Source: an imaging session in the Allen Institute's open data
# The same stimulus, a shifting balance of synapses: glutamate input to one neuron in mouse visual cortex

For 21 minutes a mouse watched what appears to have been one brief stimulus, repeated nearly a thousand times. Summed over 82 synapses of one neuron in its visual cortex, the excitatory input soon became fairly steady. The share each synapse supplied kept changing. While the animal sat still, the balance slid slowly from some synapses to others. When it moved, the pattern often jumped, and the slide began again. A few synapses fell silent, others grew, and some shifted their release by a fifth of a second.

The likeliest cause is the position of the eye, though that is an inference. Whatever the cause, a stimulus presumably constant on the screen was far from constant for this neuron.

## The system and the experiment

A neuron in primary visual cortex receives thousands of excitatory synapses, from neighbouring cells, the thalamus and other cortical areas. Each can release glutamate when its own axon fires. The neuron studied here carried iGluSnFR4f, a fluorescent glutamate sensor fast and sensitive enough to report release at single synapses (Aggarwal and colleagues, 2025, Nature Methods). The signal therefore samples what the neuron is told. Its inhibition, voltage and spikes are invisible.

The mouse was a twelve-week-old wild-type male, head-fixed on a running disc. A two-photon microscope followed dendritic branches, logged as belonging to one neuron, for 34 minutes in two planes about 54 µm apart. The cell's type, layer and depth were not recorded, so "upper" and "lower" are only labels for the planes. The upper branches yielded 62 release sites and the lower branches 20. I call these 82 sites synapses, although some may blend close neighbours. Response sizes are percentage changes in fluorescence, averaged over the response unless called a peak.

The protocol was an oddball block, in which rare stimuli interrupt a repeated standard, followed by receptive-field mapping. No record of stimulus times, stimulus identities, running or eye position came with the data. The synapses themselves, however, answered on a strict beat: about 0.3 s of glutamate every 1.267 s. That beat implies pauses of about 0.58 s between stretches of imaging, as the session log independently does. Times below run from the start of the summed response, since true visual latency is unknown.

The responses divide the session into four parts. About 128 stimuli evoked varied patterns, about 990 evoked the slowly changing pattern of a repeated standard, and another 128 were varied again. The last eight minutes had a faster beat of 0.533 s, presumably the mapping. I assume that the stimuli were drifting gratings and that the varied blocks sampled directions. Bouts of slight tissue shake, present during 31% of the slower stimuli, stand in for body movement.

## The input pattern slides in stillness and jumps with movement

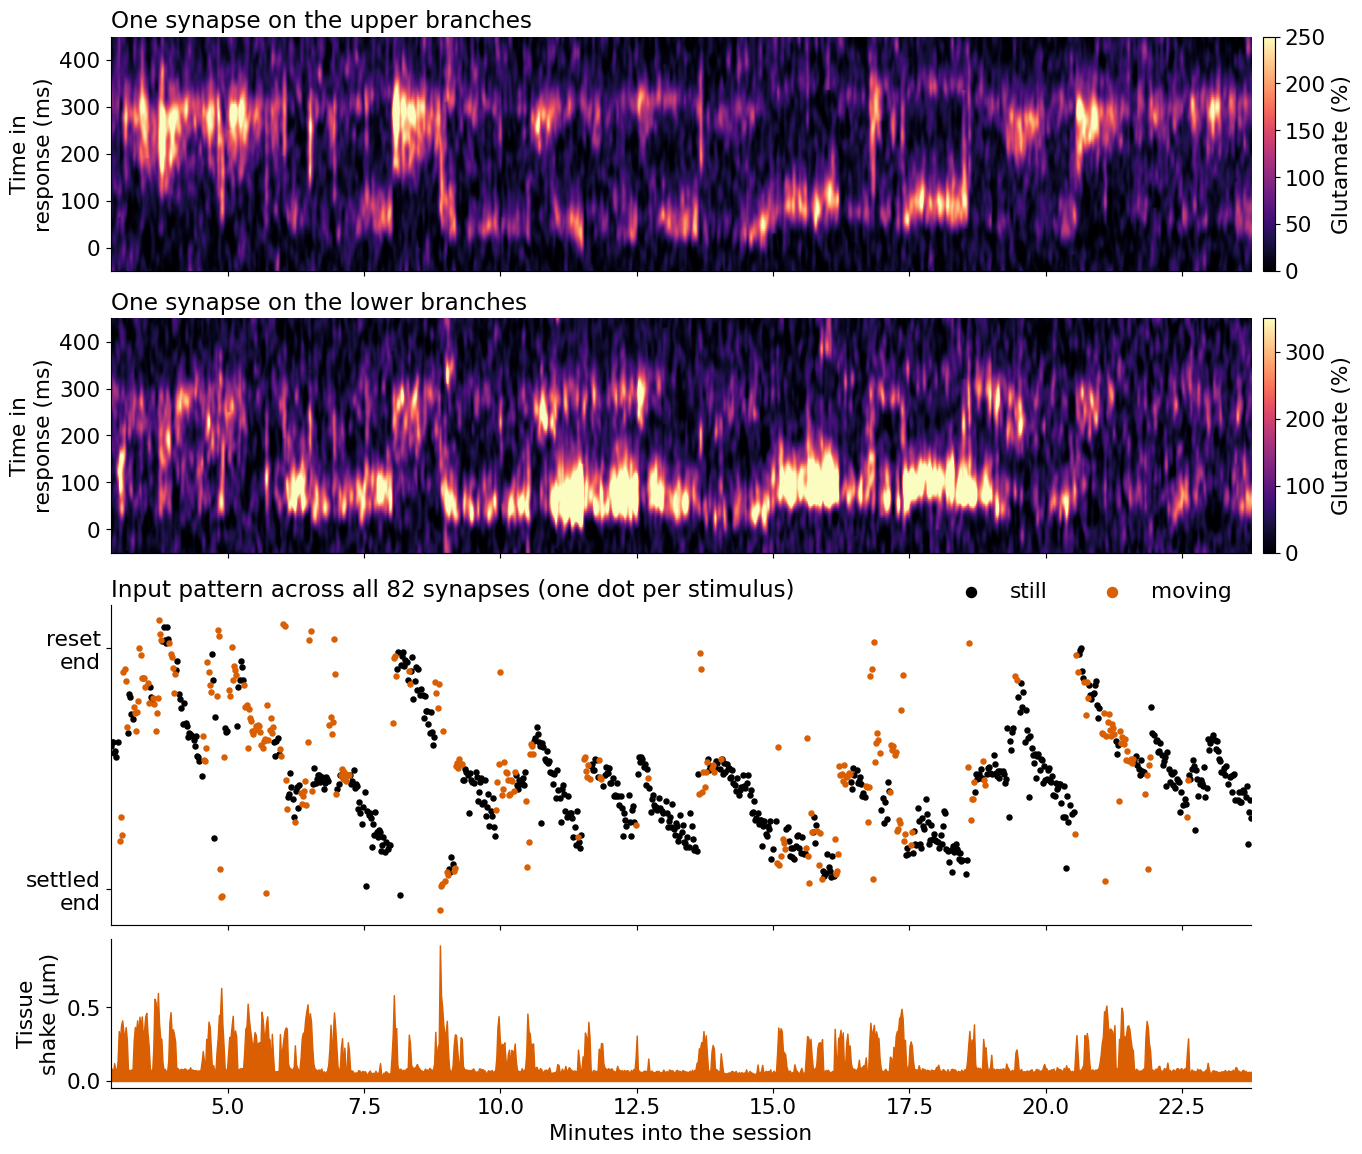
The top two panels follow two synapses through the repeated block, each column being one stimulus. Both alternate between releasing early and releasing late, often switching together although they lie in different planes. Across all 82 synapses, the largest changes in pattern fall along a single curved path. Position on that path, shown in the third panel, traces a sawtooth.

In 13 of the 14 still periods longer than about 20 s, the pattern slid the same way, towards what I call the settled end. At its typical speed it would cross its usual range in about two minutes. Jumps were far quicker, often taking only one or two stimuli. Of 28 jumps larger than about a fifth of the range, 25 came within two stimuli of a movement, where chance would give about 13. Eighteen went back towards the opposite, reset end, and ten went the other way. The path almost closes into a loop, however, so the direction of the largest jumps is ambiguous.

The change often outlasted the movement. Of 45 bouts, 14 left the pattern at least a fifth of its range nearer the reset end, where equally long still stretches would give one or two. Old patterns also came back: the arrangement seen at eight minutes returned at 21. Lasting synaptic plasticity is therefore an unlikely explanation.

A shift of focus is the obvious dull rival, since movement displaces the brain. But changes in a synapse's response across a bout were unrelated to changes in its resting brightness (correlation −0.06), and larger focus shifts did not bring larger changes of pattern. Nor could defocus turn an early response into a late one. The lower branches predicted the pattern on the upper branches in held-out stimuli with a correlation of 0.77, against at most 0.25 when the two were misaligned in time. The cause is shared by distant branches and probably lies upstream of them.

## Synapses trade places and timing while their sum changes little

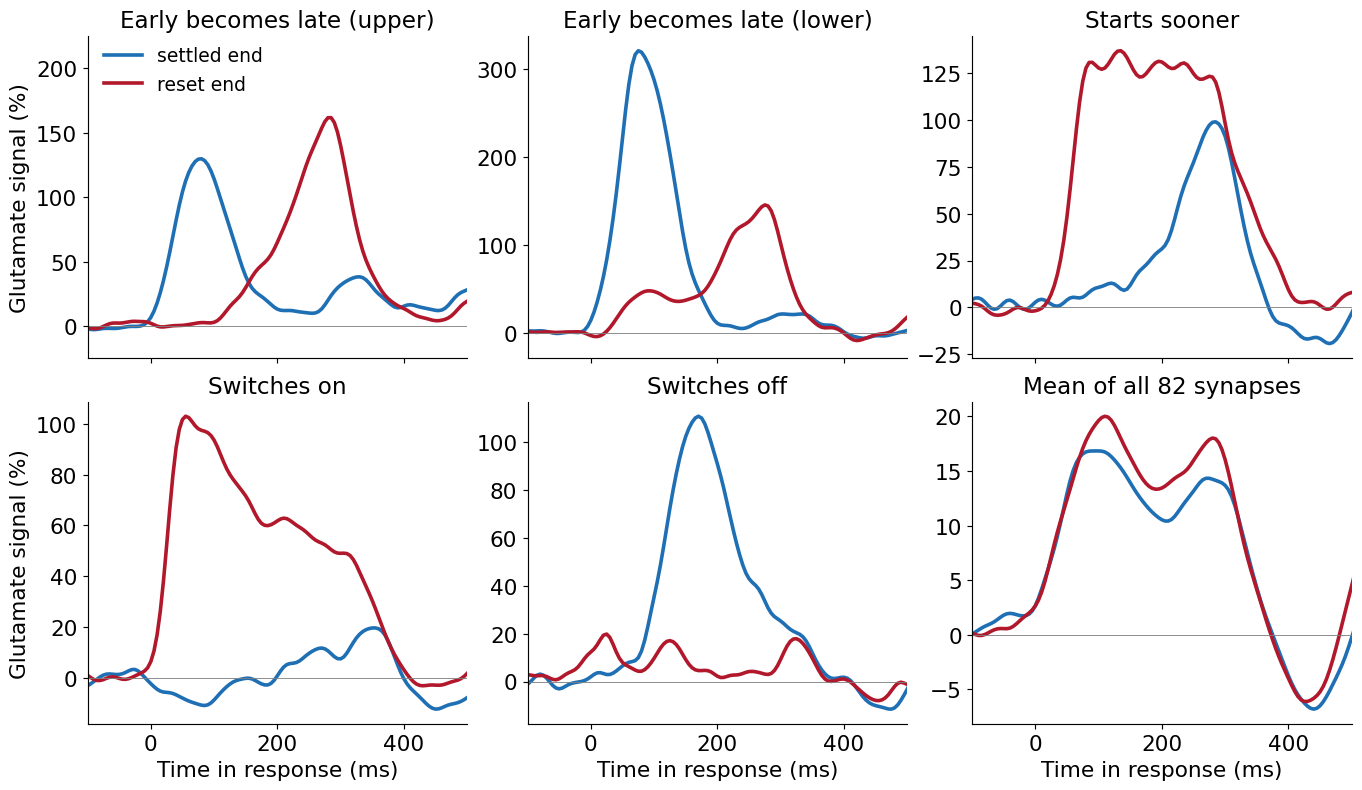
The figure compares the two ends of the path, in stillness only, for five of the clearest synapses. Each synapse's stimuli were sorted using only other, distant synapses. One peaked at 80 ms at the settled end and at 280 ms at the reset end. Another, in the other plane, moved from 75 to 275 ms. A third reached half its peak at 225 ms in one condition and at 60 ms in the other. A fourth went from a response of 2% to one of 68%, while a fifth fell from 47% to 9%.

In all, 53 of the 82 synapses depended on position along the path more than chance allows. For most the effect was modest, but in 16 it explained between a tenth and 38% of the variance from one stimulus to the next. About two dozen changed their response at least twofold, some favouring each end. The turnover was partial: response sizes at the two ends correlated at about 0.6, and the six strongest synapses responded throughout. The changes largely cancelled. The average synapse gave 12.8% at the settled end and 14.7% at the reset end, with nearly the same time course.

My best guess at the mechanism is gaze. Many visual neurons, the classical simple cells among them, fire when a bright or dark bar of a grating crosses a particular spot on the retina. If the grating always starts in the same place, a small turn of the eye changes when that bar arrives. A response can then come earlier, come later or miss a brief presentation altogether, while the sum over many such cells hardly changes. Head-fixed mice make saccades of around 12 degrees, almost always together with attempted head movements (Meyer, O'Keefe and Poort, 2020, Current Biology). Saccades followed by slow drift of the eye would produce this sawtooth.

Arousal is the main alternative, because it too rises with movement and fades slowly. It fits less well. Some jumps clearly went towards the settled end, and during one 35 s stretch of almost continuous movement the pattern kept sliding that way. Simple fatigue, relieved by movement, would not explain the synapses that grew stronger during the slide.

One result does count against the simplest gaze account. Release between stimuli, when the screen was presumably blank, also predicted position on the path (correlation 0.60). Some inputs may see the edge of the screen, or may carry eye position or internal state directly. Only a record of the eye could decide.

## Repetition costs little after the first two minutes

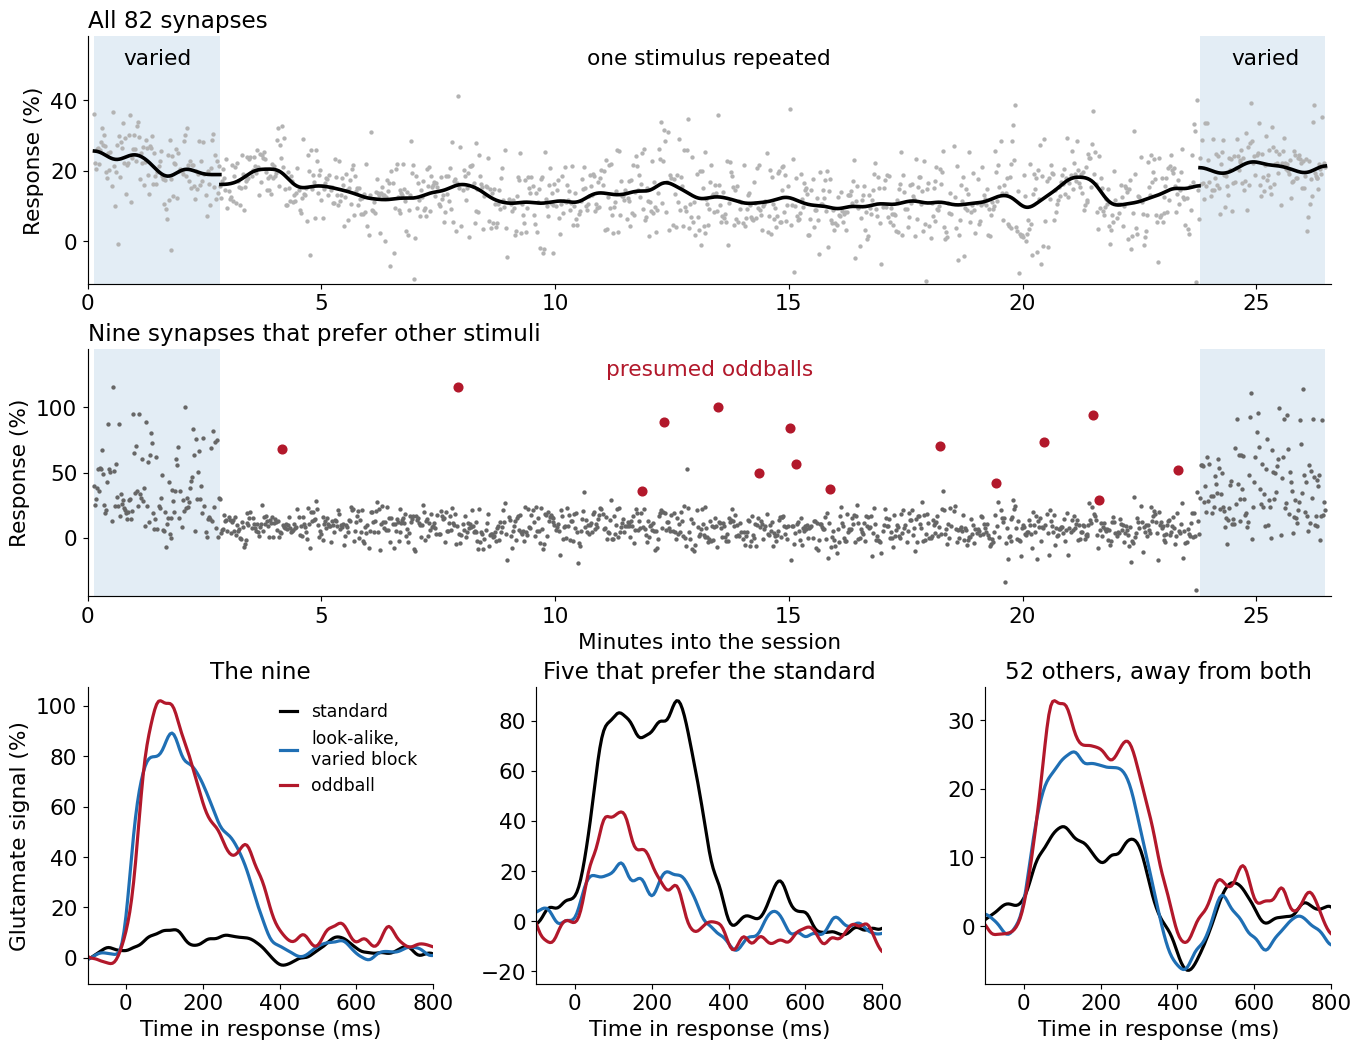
The top panel shows the response of the average synapse through the three slower blocks. It was 21.5% in the first varied block, 13.0% during repetition and 20.8% in the second varied block. The sensor's resting brightness halved over this period, but the recovery shows that bleaching does not explain the low middle stretch.

It is tempting to call the whole difference adaptation, but only about half of it built up during repetition. The response averaged 17.5% over the first two minutes of the standard and then held at 12 to 13% for the remaining nineteen. Part of that early fall reflects the sawtooth, because the block began with the pattern near the reset end. At a matched position on the path, the decline was from 15.4% to 12.4%, about a fifth. Even this may not all be due to repetition, since the response had already fallen from 25% to 19% within the first varied block, when bleaching was fastest.

Of the five synapses most strongly driven by the standard, three declined by 10 to 30% at a matched position. Evidence for a lasting after-effect was mixed. Four of the five were weaker in the second varied block than in the first. Across all synapses, however, preference for the standard did not predict weakening (rank correlation 0.05).

A modest adaptation probably acts early, and the rest of the gap may simply mean that the standard was a poor stimulus for this set of inputs. Adaptation complete within a stimulus or two would look the same, and cannot be excluded.

## Rare stimuli call up a different set of inputs

In the varied blocks, two groups of synapses stood in opposition. When a group of nine was strongly driven, the five that answered the standard best were weak, and the reverse (correlation −0.50). This division was much the same in both varied blocks, more than twenty minutes apart. The neuron thus receives inputs with conflicting preferences, probably for different orientations.

During repetition the nine responded weakly, but on 15 isolated stimuli, marked red in the middle panel above, the balance swung their way. These are presumably oddballs, though the weakest four are borderline, and 11 of the 15 occurred while the mouse was still. The nine rose from 8% on the preceding standards to 67%, and the five fell from 70% to 21%. Because these groups largely served to identify the oddballs, the fairer test is the 52 synapses that belonged to neither and lay well away from both. Their response rose from 11% to 25%. It rose on all 15 occasions, and about equally in the two planes.

A doubling could be a surprise signal, or just the answer to a better stimulus. Stimuli in the varied blocks that evoked a similar pattern offer a rough control. They drove the nine almost equally, at 64%, and drove the 52 others to 20%. About two thirds of the oddball's advantage was therefore present without any broken run of standards.

The remaining surplus, 25% against 20%, is only marginally reliable (p about 0.05), and picking oddballs by their responses favours large ones. Other work finds a true enhancement for deviant stimuli in the upper layers of mouse visual cortex, at 150 to 230 ms (Gallimore, Ricci and Hamm, 2023, preprint). This session leaves room for a small one, but most of the oddball response here looks like the ordinary tuning of unadapted inputs. Oddballs that failed to drive the nine, such as omissions, would have been missed.

## In stillness the input rings at five cycles per second

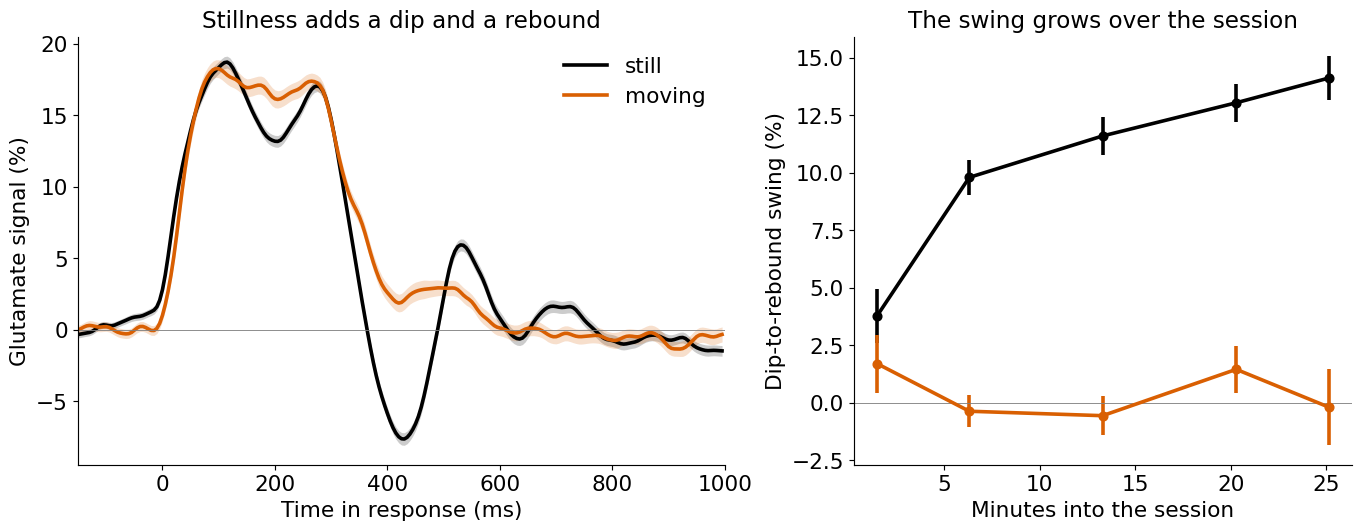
Movement barely altered the size of the summed response, which was 15.3% when moving and 14.5% when still. It transformed what came next. In the moving mouse, glutamate simply subsided. In the still mouse it fell about 8% below its prior level at 430 ms, rebounded to 6% above at 530 ms, and rose faintly again near 700 ms. Averaged around dip and rebound, the swing was 11% in stillness and 0.3% during movement.

Unlike the sawtooth, this rhythm moved the inputs together. The swing appeared at 76 of the 82 sites, although diffuse glutamate from the surrounding tissue probably contributes to that count. The two planes shared a fluctuation near 5 Hz that was three to four times as powerful in stillness as in movement. It was unrelated to tissue displacement at that frequency, which argues against a breathing or pulse artefact.

The rhythm also grew. In still periods the swing was under 4% in the first varied block, 9.8% in the first third of repetition and 14.1% in the last varied block. The growth held when only the first ten seconds after a movement were compared, so longer rests do not account for it.

Similar 5 Hz bouts, both spontaneous and visually evoked, occur in the membrane voltage of mouse visual cortex. Earlier work has tied them to the loop between thalamus and cortex, and to stimulus familiarity (White and colleagues, 2026, Communications Biology, and studies cited there). The dip shows that, for this neuron, the rhythm includes a withdrawal of ongoing excitation, whatever inhibition may add. Its growth carried over to the varied stimuli, so falling alertness seems a better guess than familiarity with the standard.

## A few synapses carry much of the drive, and a few are suppressed

Varied stimuli raised glutamate at 74 of the 82 sites, but only 46 rose by more than the imaged field as a whole. The weaker responses may partly be background. For the standard, the strongest fifth of the synapses supplied 56% of the summed response. The median synapse gave 10% and the strongest about 80%.

Six synapses were suppressed by the standard. They were otherwise active, producing 0.4 to 1.2 large release events per second, against a median of about 0.5 for all synapses. Their parent cells presumably fire between stimuli and are inhibited during them. Sites were found by their activity, so silent synapses could not be counted.

The presumed mapping stimuli acted quite differently from the slower ones. Forty-eight synapses followed their beat, yet only about 6% of presentations evoked as much summed input as a typical varied stimulus. These rare large responses tended to reach both planes at once. This is what would be expected if the branches draw on a shared, small part of the visual field.

## Neighbours share little beyond three micrometres

Sites within 3 µm of each other responded alike to the varied stimuli, with a mean correlation of 0.32. At 3 to 10 µm the figure was 0.02, no higher than the 0.03 of more distant pairs. The very local likeness could reflect real clustering, but shared light or spilled glutamate would produce it too. Five of the nine oddball-driven sites did lie within about 8 µm of each other, and so may represent fewer than five independent inputs. In general, though, a stretch of dendrite did not have a preference of its own.

Distant synapses that preferred the same stimuli did tend to fluctuate together in the pauses between standards. The resemblance between these two kinds of pairing was weak but real: a correlation of 0.18, or 0.13 without the fluctuation common to all synapses, where shuffling rarely exceeded 0.05. Similarly tuned parent cells are probably connected or share a source, so a trace of their tuning survives between stimuli. These pauses lasted under a second, however, and are not true rest.

## What this neuron suggests

This is one cell in one mouse, with stimuli and behaviour inferred from the recording. Within those limits, three influences on its excitation can be told apart. The stimulus selected which synapses were eligible to respond. A slow variable, probably gaze and often reset by movement, changed how strongly and when many of them did so. Stillness added a rhythm common to most.

The second influence left only a modest trace in the summed input, yet it could matter for learning about repetition. Any adaptation or plasticity that works synapse by synapse did not meet a thousand identical events here. It met inputs whose strength and timing changed over tens of seconds. There was no sign that this spared them, however: the most changeable synapses kept no more of their early response than the steadier ones.

